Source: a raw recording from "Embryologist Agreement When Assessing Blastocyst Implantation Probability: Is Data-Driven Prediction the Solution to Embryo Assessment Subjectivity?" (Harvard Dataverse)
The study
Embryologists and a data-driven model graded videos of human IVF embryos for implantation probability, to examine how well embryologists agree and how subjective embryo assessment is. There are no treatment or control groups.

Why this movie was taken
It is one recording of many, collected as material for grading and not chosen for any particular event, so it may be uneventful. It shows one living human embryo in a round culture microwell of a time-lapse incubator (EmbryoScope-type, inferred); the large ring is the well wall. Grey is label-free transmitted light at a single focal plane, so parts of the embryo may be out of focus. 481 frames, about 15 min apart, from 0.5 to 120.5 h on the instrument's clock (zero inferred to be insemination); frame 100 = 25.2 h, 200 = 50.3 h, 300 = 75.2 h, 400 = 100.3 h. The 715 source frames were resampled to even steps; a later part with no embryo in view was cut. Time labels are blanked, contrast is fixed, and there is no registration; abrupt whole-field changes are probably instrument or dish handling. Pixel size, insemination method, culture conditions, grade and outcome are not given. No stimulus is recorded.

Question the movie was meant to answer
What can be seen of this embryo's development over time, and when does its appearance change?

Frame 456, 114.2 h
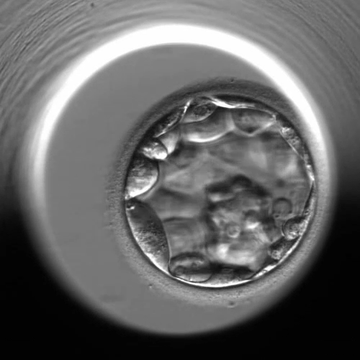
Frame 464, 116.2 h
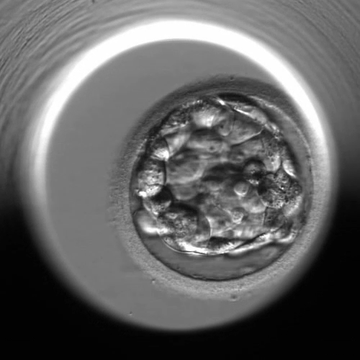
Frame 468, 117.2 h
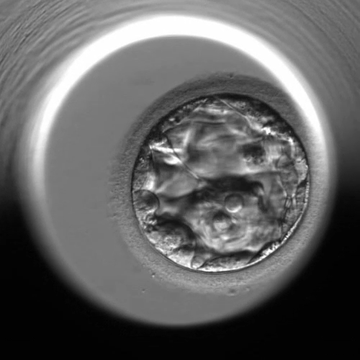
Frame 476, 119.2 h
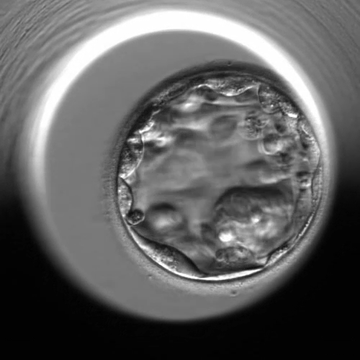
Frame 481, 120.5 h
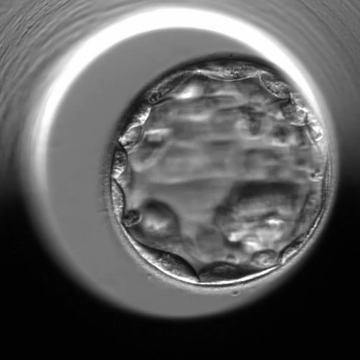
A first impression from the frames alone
After collapse the blastocyst refills faster than it first expanded and passes its earlier size without leaking. Seen in frames: the embryo collapses between 116.0 and 116.2 h, is back near its earlier diameter by 119.2 h, and is larger at 120.5 h. The notes' diameter ratios imply that it regained roughly half its peak volume in about 3 h, whereas first filling over a comparable volume range took about 7 h. Inference: lower back-pressure, pumping capacity already in place, or residual solute and a slack zona could speed refilling. Exceeding the volume at which it failed suggests that junctions or the leak site were strengthened. Established: tight junction sealing and cortical tension limit blastocyst size in mouse.

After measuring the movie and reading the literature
Collapsed human embryo refills faster than before
After suddenly losing its fluid, one human embryo refilled about 1.7 times faster than it had first grown over the same sizes and ended larger than before, though the cause is untested.

Tests that would establish a cause were not possible: there is no matched embryo without collapse, no pressure, cell count or ion measurement, and only three embryos were examined. What follows is a measurement with an untested explanation.

This human blastocyst lost its fluid abruptly just after 116.0 h, drew back from its shell, and refilled at once. In this one collapse, refilling was faster than first expansion at the same size. By eye, radius 88 to 103.4 px took 3.9 h the first time and 2.2 h after collapse; two semi-automatic measurements give ratios of 1.6 and 1.8. They share images and are imperfect near the bright well wall. A single focal plane, the spherical assumption and 15-min resampling could alter the ratio, but raw edge kymographs show the steeper refill directly. The reader's 7 h versus 3 h included a slow phase.

The old size was regained about 3 h after collapse. Final volume was 1.22 to 1.26 times the earlier maximum, or about 1.16 if the overshooting contour trace is taken literally. 'Without leaking' rests on only about 1.25 h.

The shell recoiled quickly but incompletely: inner radius 103.5 px under load, 75 before expansion, then about 91, 89, and 86-87.5 once the embryo touched it. That this lowers resistance is inference. The embryo was in contact through most of the refill, so the shell was not simply slack, and recoil may have been cut short by refilling.

Against this reading, the contour trace shows growth already accelerating before collapse (0.147 of peak volume per hour) and no step just after (0.156); the arc fit shows a plateau, then a rise. Growth also stayed fast above the old maximum. Ordinary developmental acceleration is therefore as likely as mechanics; more trophectoderm cells go with faster expansion after thawing (PMC6334947). Strengthened junctions are not supported.

Two of two other movies opened agree in direction. In YXYG, matched widths give ratios of about 1.9 to 3.6, but that embryo had stalled beforehand and one row tracked poorly; VJEC was judged by eye. Zona recoil was measured in one of three embryos.

Collapse with recovery within about 3 h is known in human embryos (PMC11247853). What is left is the equal-size rate comparison and the partial zona recoil, not found in passages read; the source paper was unavailable. This is a sound measurement on an ordinary event, worth testing across the deposit.

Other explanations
(1) Ordinary developmental acceleration (more cells and pumps later), about 40%. For: first expansion had already sped up from about 0.04 to 0.10-0.15/h, and the trace shows no step across the collapse. Against: arc-fit rate was flat before collapse. No non-collapsing control.
(2) Residual solute or pumps raised after collapse, about 15%. Not testable in grey images.
(3) Junctions or leak site strengthened (the reader's idea), about 5% as main cause. Only support is passing the old size; if failure depends on tension or chance, the same is expected, and observation ended about 1.25 h later.
(4) Imaging artefact. Single focal plane, spherical volume assumption, bright well rim, out-of-focus top edge, change to an elliptical outline (about 219 by 228 px at 481, by eye) and 15-min resampling can alter the ratio and the final gain. About 5% that they created the direction, since raw kymographs on left and lower edges show the steeper refill.
(5) The comparison window: the slow phase at 436-447 explains part of the reader's 7 h vs 3 h, not the direction.

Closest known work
Nearest opened: PMC11247853 (passages read): AI-measured collapse in human blastocysts with shrinkage and recovery duration; states most embryos re-expand within 3 h. Same: rapid collapse, about 3 h recovery. Left as new: refill compared with first expansion at equal size, and partial zona recoil, neither seen in the passages read.
PMC6993169 (passages read): collapse as >50% volume loss; discusses energy and pump demand in re-expansion; outcome study.
PMC6334947 (passages read): frozen-thawed human blastocysts, expansion rate correlates with trophectoderm cell number. Supports rival 1; thawing, not spontaneous collapse.
PMC8933899 (passages read): expansion rate in human blastocysts, ignoring collapses.
PMC10546075 (passages read): review; mechanism unclear.
PMC12043133 (passages read): sodium and collapse in mouse trophectoderm; no matched-volume rates seen.
PMC11595650 (opening only; not opened): blastocyst expansion and zona thinning, could overlap.
Mouse lumen pressure and zona mechanics were searched for but not found in the open collection.

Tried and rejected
Free contour trace: drifts outward at top and right from frame 462; kept only as one of three checks. Ellipse fit: locked onto the outer zona from 476 on. Arc fit: under-reads absolute radius; used for relative change. Zona thickness as a stress measure: follows radius by geometry, not used. VJEC kymographs: edges too unclear for a rate. 'Slack zona throughout refill': rejected, contact by 466-467. 'Junctions strengthened': not testable. An earlier YXYG comparison over unequal width ranges was replaced by matched ranges.

